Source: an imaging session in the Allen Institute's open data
# When the stripes stop, a sixth of imaged visual cortex neurons come on, deep cells first

When a steadily repeating grating failed to appear, the visual cortex of this mouse did not fall quiet. The neurons that had been answering the grating faded, and a set of similar size took over. These cells look at first like detectors of a broken rhythm, but mostly they are not. They start to rise after every grating, and the next grating normally cuts them off. Many are excited by a small patch of stripes and suppressed by a whole screen of them. When the screen goes grey, the deepest come on about a quarter of a second ahead of the most superficial, on average.

## The circuit and the experiment

The primary visual cortex (V1) is the main cortical target of the visual thalamus. It exchanges connections with its neighbour, the lateromedial area (LM). In both areas a stimulus recruits inhibition along with excitation, so it can lower a neuron's firing as well as raise it.

This Allen Institute OpenScope session followed 1,860 neurons for 73 minutes in a 19-week-old female mouse, 1,088 in V1 and 772 in LM. Each area was imaged about 11 times a second at four depths, nominally 60, 200, 320 and 390 µm. The calcium indicator, jGCaMP8s, was concentrated in cell bodies and targeted to excitatory and inhibitory neurons alike, so no cell's type is known. The mouse had no task and ran on a disc for 69% of the time.

In the 27-minute rhythm block, one full-screen drifting grating appeared 2,239 times, for 0.37 s each time, with 0.33 s of grey between. Occasionally it came early, came late or was left out, which produced 68 pauses of about a second or more. A later irregular block showed the same grating after unpredictable waits of 0.13 to 1.5 s, also with omissions, and held 111 such pauses. Two mixed blocks, before and after the rhythm block, kept the beat but varied the grating among 14 directions. Two other grating blocks are not considered here. A film and small patches for mapping receptive fields ended the session.

Signal sizes are given in noise units, multiples of each cell's own frame-to-frame noise. Errors are standard errors unless stated otherwise.

## Two populations take turns

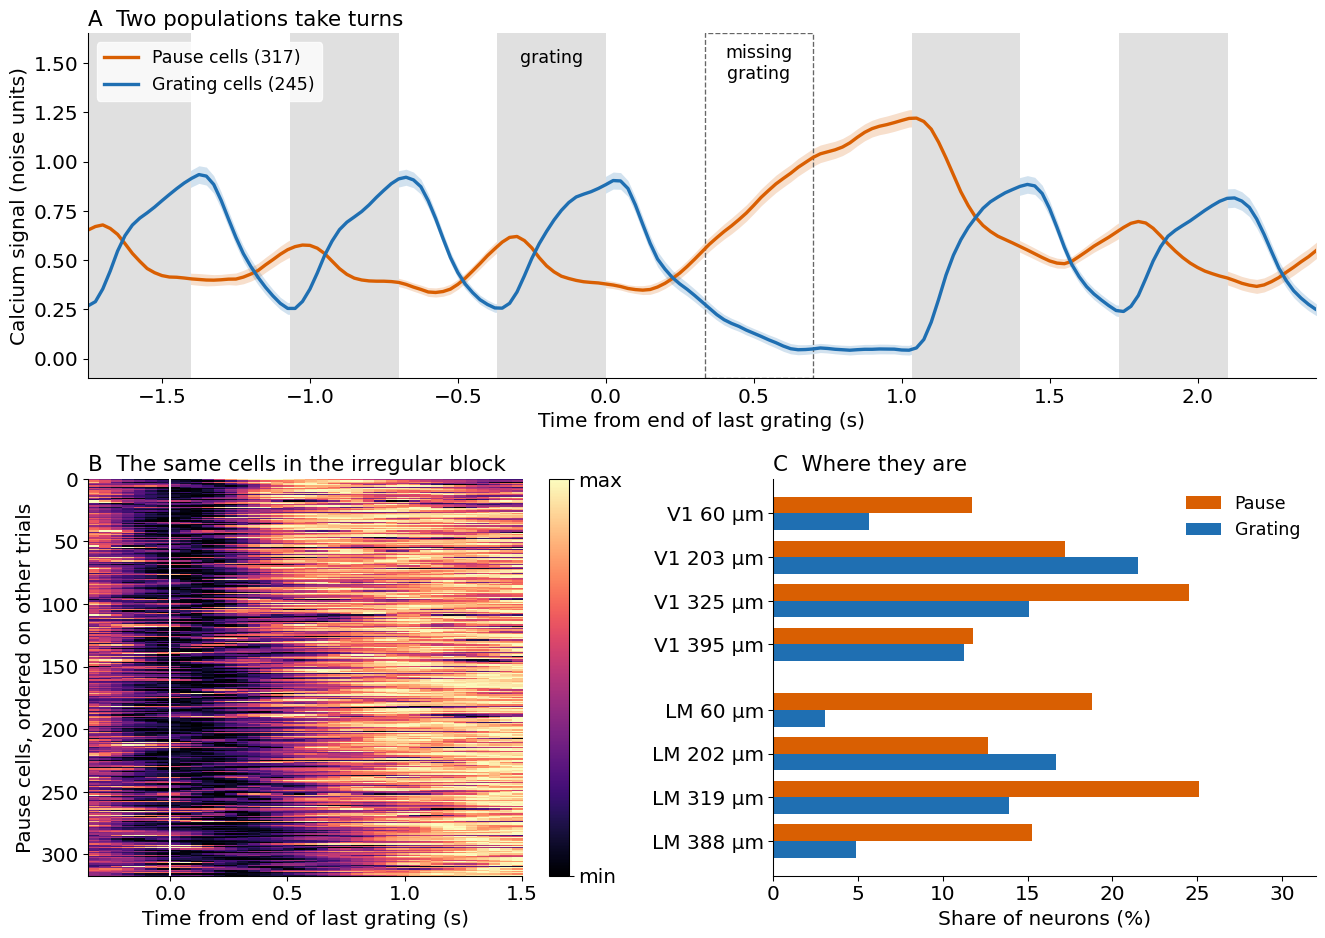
During the long pauses of the rhythm block, 317 neurons (17%) became reliably more active. They are called pause cells here. The repeated grating clearly excited 245 neurons (13%), the grating cells, and more responded weakly. Few pause cells also rose clearly during the grating. Because one population rose as the other fell, the average over all neurons changed little.

Pause cells began to climb about 0.15 s after a grating ended, well before the next was due at 0.33 s (panel A). On ordinary cycles the next grating arrived and pushed them down again. When it did not arrive, they continued upward with no visible step at the expected moment. When a grating finally came, their signal fell halfway within 0.16 s. Part of the slow climb is calcium accumulating, since estimated spiking levelled off 0.5 to 0.7 s into the pause.

The cells did not need a rhythm. In the irregular block 94% of them rose again, 71% strongly enough to pass the test on their own (panel B). Nor was the rise a product of movement, because the mouse did not change speed during these pauses and the rise was as large at rest as in running. It was about seven times larger in the cell bodies than in the surrounding tissue.

The balance varied with depth similarly in both areas (panel C). At 200 µm grating cells led, 136 to 107. At 60 µm pause cells outnumbered them 60 to 19. Pause cells were commonest near 320 µm, where they made up a quarter of the neurons in each area. These shares are probably too low, especially in the top and bottom planes, because weak signals hide responses.

The likely mechanism is release from suppression, perhaps with a rebound above the resting level. The session had no long blank to separate the two. But when the film gave way to a mostly grey screen, pause cells jumped, then lost about two-thirds of the gain within two minutes. In other work too, spiking in mouse visual cortex ramps straight through an omitted image, with no response locked to the expected time (Nitzan and Buzsáki, 2025, Science Advances).

## Many pause cells are excited by a small stimulus

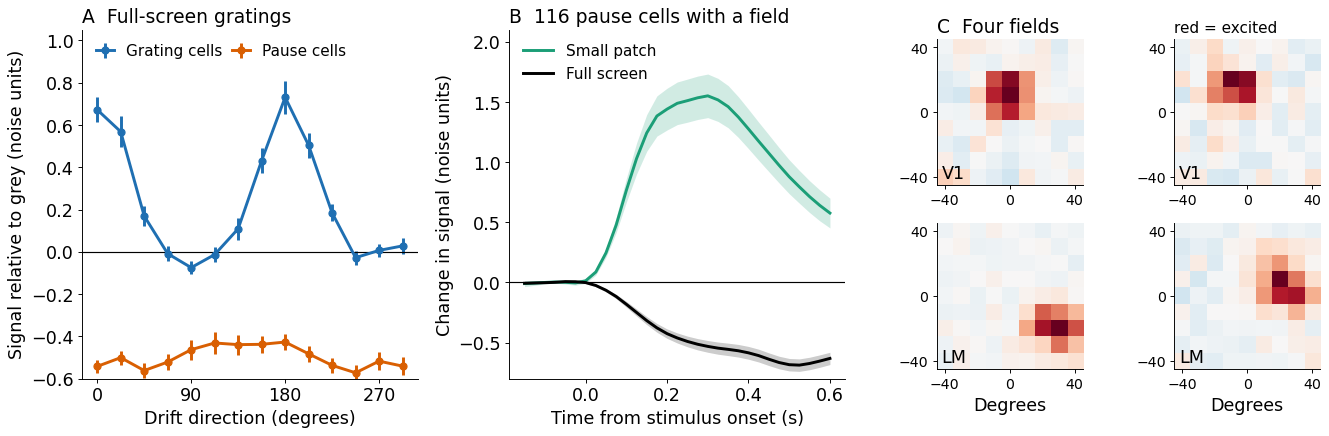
The suppression of pause cells was broad. For all 14 directions, the group sat below the level it reached late in a grey pause, whereas grating cells responded selectively to the repeated grating and its reverse (panel A). Half of the pause cells (163) averaged below grey in every direction. Only 20% were clearly excited by any full-screen grating, usually one far in direction from the repeated grating.

Yet many did not simply prefer a blank screen. A patch of grating 20 degrees wide revealed an excitatory receptive field in 116 of them, or 37%, against 36% of grating cells and about a quarter of the remaining neurons. A patch in the right place raised their signal by 1.45 noise units, measured on trials not used to locate the field. The full screen lowered it by 0.51, starting from the higher level reached in a pause (panel B). The patch response was at least as large as that of grating cells (1.17). The clearest fields were compact and ordinary in appearance (panel C). Even among the 163 cells that no full-screen direction lifted above grey, 54 had such a field. In addition, 80% of pause cells repeated their activity pattern across two showings of the film.

The probable explanation is surround suppression, in which stimulating the area around a receptive field inhibits the cell. It affects most neurons in mouse V1 (Ayaz and colleagues, 2013, Current Biology). On this reading, many pause cells are ordinary visual neurons for which a full screen brings more inhibition than excitation. The session cannot prove that size is the cause, because the patches also had finer, lower-contrast stripes that flickered faster. The mouse ran throughout the mapping, but the full screen suppressed these cells during running too.

Some pause cells may be VIP interneurons, an inhibitory class that high-contrast gratings suppress. Millman and colleagues (2020, eLife) found such suppression common in VIP cells and rare in other types, and cite 1–5% as the classical share of suppressed neurons. Pause cells here are too numerous for VIP cells to be a likely full account, though any rebound would inflate the comparison.

## The deepest cells rise first

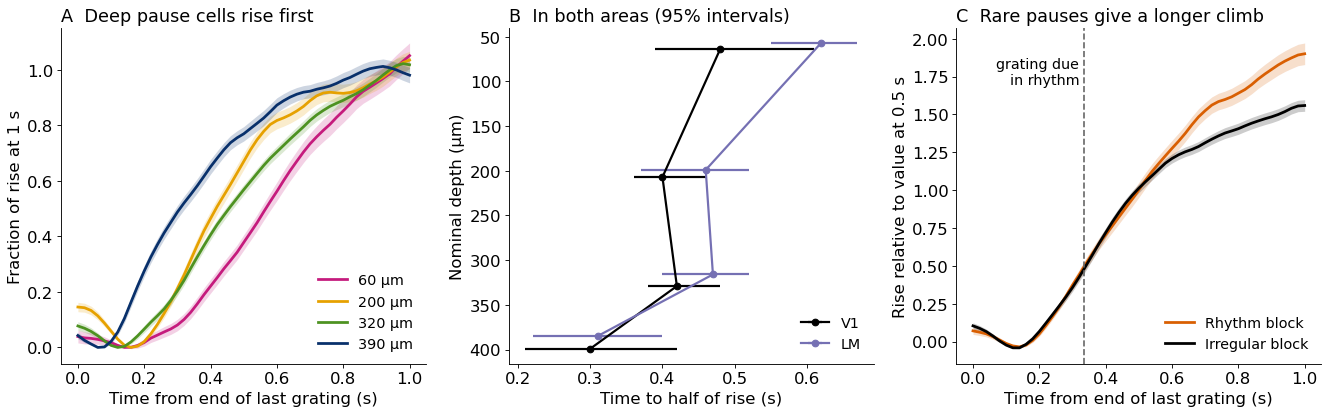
Pause cells did not rise together. Those near 390 µm completed half of their one-second rise 0.31 s after the grating ended (95% interval 0.24–0.38 s). Those at 60 µm took 0.57 s (0.50–0.63 s). The two middle depths lay between, at 0.42 and 0.46 s, and could not be told apart (panel A). Every depth held fast and slow cells, and depth explained only about 15% of the variation among them.

Both areas showed this order (panel B). From deepest to shallowest plane, the half-rise time went from 0.30 to 0.48 s in V1 and from 0.31 to 0.62 s in LM. The trend was firm in LM and only marginal in V1 alone. Superficial LM was the extreme case: its pause cells had barely started by the time a grating was normally due, so a steady rhythm kept them almost entirely out of play.

The order held in the irregular block, which played no part in choosing these cells (0.29 against 0.53 s). It was weaker in the mixed blocks, where deep LM lost its lead. Sluggish calcium signals in superficial cells are unlikely to explain it. Fluctuations died away about equally fast in the top and bottom planes, with time constants of 0.25 to 0.29 s, and estimated spiking showed the same deep lead.

The climb makes the population a rough stopwatch. A readout of all neurons, trained on the irregular block, estimated the time since the last grating in the rhythm block with a mean error of 0.13 s, against 0.20 s for always guessing the middle of the range. The staggering was not needed, since the pause cells' summed signal did as well. Nothing here shows that the mouse used this information.

The cause of the order is a guess. Deep neurons may rest closer to threshold and resume firing as soon as inhibition lifts. In keeping with this, 80% of the deepest pause cells stayed raised for minutes after the film ended, against about half at other depths. Superficial neurons may be under slower inhibition, or may have to wait for excitation to build up from below.

## The rhythm adds, at most, a late extra climb

A true error signal should be much larger when a pause is surprising. Most of the pause response was not. Across all neurons, the pattern of rises and falls was similar in the rhythm and irregular blocks (correlation 0.78, compared with 0.90 between two sets of pauses within the rhythm block). The mixed blocks matched less well (0.4–0.6), so which cells rise may depend partly on stimulus or state. Among 474 rising cells chosen equally on the rhythm and irregular blocks, the irregular response was 92% of the rhythm response. It was 72% when compared only with the late rhythm block, where image brightness was matched.

The shape did differ (panel C above). Scaled to match at half a second, the two curves separated at about 0.6 s. After the first half second, the signal gained a further 80% in the rhythm block (95% interval 67–94%) but only 50% in the irregular block (41–59%). The gap was clear during running and uncertain at rest, and its size depended on which moments were compared.

This late part could be a modest response to surprise, but it showed no sign of being learned. It was already roughly 70% in the opening mixed block, and 72%, 90% and 76% in successive thirds of the rhythm block. A simpler possibility is that pause cells tire when pauses come often. The typical time between long pauses was 17 s in the rhythm block and 1.4 s in the irregular one, which also came later. Rhythm-block pauses that closely followed another did give less late growth (62%), though that trend was not statistically secure.

Huang and colleagues (2026, Science Advances) found nearly identical responses to unexpected timings in regular and irregular sequences, in more medial visual and parietal areas. This session agrees for the bulk of the response and leaves the late part open.

## The preceding wait barely changes the next peak

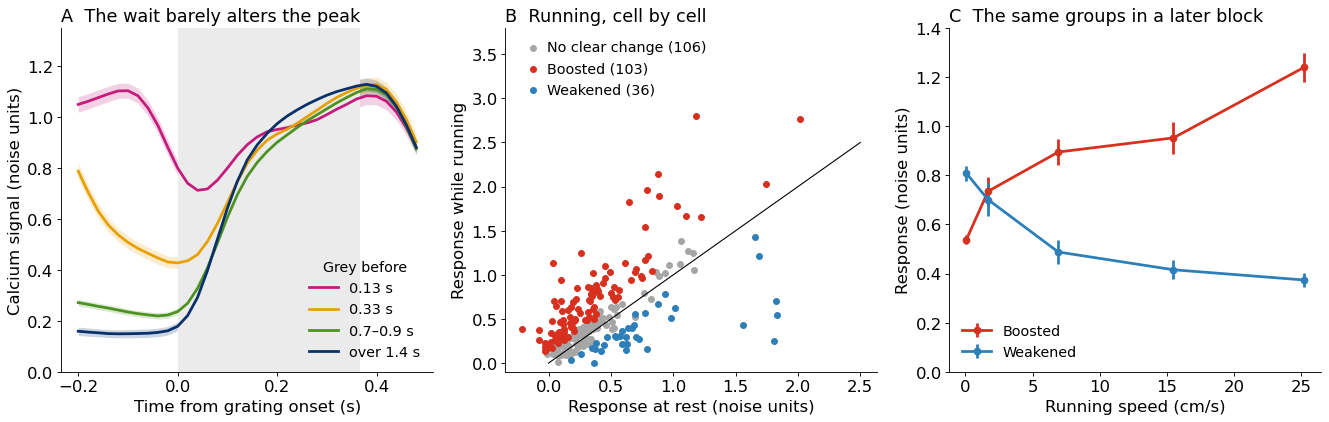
If each grating left its cells fatigued, a long rest should bring a much larger response. Grating cells instead reached nearly the same level whatever the wait (panel A). In the irregular block, their peak after waits of 0.48 s or more stayed within 2% of the peak after 0.33 s, with errors of 2–3%. Only the shortest wait, 0.13 s, lowered it, by 8% with running allowed for.

Some of that constancy is calcium left over from the previous grating. Without it, the new response was 21% smaller after the shortest wait than after the longest, and 9% smaller after 0.33 s. By half a second only the opening burst was still reduced, by about a tenth.

The flat average also hid opposite tendencies. Twenty-four grating cells peaked higher after longer waits and nine peaked lower. Both groups kept their habit in the rhythm block, changing by +23% and −29% after a long pause. The first group behaves as if its inputs recover from synaptic depression. The second may simply carry activity over from one grating to the next.

A late grating caused no general burst of surprise. After a one-second pause in the rhythm block, the response changed by −3 ± 2%. After an early grating the signal was 8 ± 3% higher, no more than leftover calcium would add. The one hint of sensitivity to timing is that the same short wait lowered the signal in the irregular block, but that rests on fewer than 40 trials in each block. One possible reason for the overall steadiness is that these cells had already adapted to so familiar a grating, leaving little for one second of rest to undo.

## Running changes which cells carry the grating

Running mattered far more than timing. Compared with nearby periods of rest, it raised the grating cells' average response by 33%, but this was no uniform gain (panel B above). Of the 245 cells, 103 were boosted and 36 were weakened. In the irregular block, an independent test, the boosted group doubled its response during running and the weakened group halved its own. Both effects grew with speed (panel C). At rest the weakened group responded more strongly than the boosted group, and by a slow walk the order had reversed.

Each cell's change was repeatable between blocks (rank correlation 0.79). Brightness between gratings shifted by about a tenth or less with running, too little for movement of the brain to account for twofold changes. Pause cells also had individual, repeatable preferences for running or rest, although these cancelled in their average rise.

The weakening may depend on the stimulus. In the second mixed block, weakened cells again lost response to gratings near the repeated direction, but not to gratings drifting the opposite way. Boosted cells gained for both. Few running trials support this comparison.

Running is known to increase the responses of somatostatin interneurons to large stimuli, among other effects (Dipoppa and colleagues, 2018, Neuron). A plausible guess is that each cell's outcome depends on whether its excitation or its inhibition grows more. Arousal and shifts of gaze accompany running and could also contribute, since no eye measurements were available.

## The two populations are intermingled, but their responses vary separately

Pause cells formed no distinct patches. A neuron within 40 µm of a pause cell had a 20% chance of being one too, against 18% for a random arrangement. Similarity of direction tuning was equally slight at 20–40 µm and beyond 250 µm, with correlations of about 0.03.

Trial-to-trial fluctuations were a little more local. With running accounted for, the average correlation between two cells fell from 0.031 at 20–40 µm to 0.017 beyond 250 µm. It was 0.015 between depths and 0.013 between areas. Touching cells were more alike, but they can share light.

Two populations that alternate so neatly might be expected to inhibit each other, so that a strong cycle for one is a weak cycle for the other. They showed no such trade-off. In V1, the size of the grating cells' response did not predict the pause cells' rise that followed (correlation −0.01), whereas pause cells in V1 and LM varied together (about 0.3). The two populations' overall levels did correlate (0.70), but each correlated as strongly with neurons in neither group. That slow, shared fluctuation scaled with each cell's resting brightness, so it may be optical as much as neural, and may inflate the pairwise values above. The stimulus seems to set whose turn it is.

## How far this reaches

These are measurements from one session in one mouse, whose earlier experience with the stimuli is unknown. Inhibition was never measured directly, so every mechanism above is an inference. The depths are not verified layers, and the 60 µm planes held so many cell bodies that they probably lay in upper layer 2/3.

The focal planes drifted by up to 15 µm, and the brightness of cell bodies against their background varied about twofold over the session. The apparent growth of responses during the rhythm block therefore cannot be read as learning. About six minutes in, a dozen neurons within roughly 200 µm of one another in superficial V1 brightened abruptly, most for tens of seconds. They never did so together again, and a small local injury is one possible cause.

The main result does not depend on comparing sizes across the session. In this cortex about as many neurons rose during a pause as fell, and most of what looked like a response to a missing grating was a climb that begins after every grating, surprising or not.

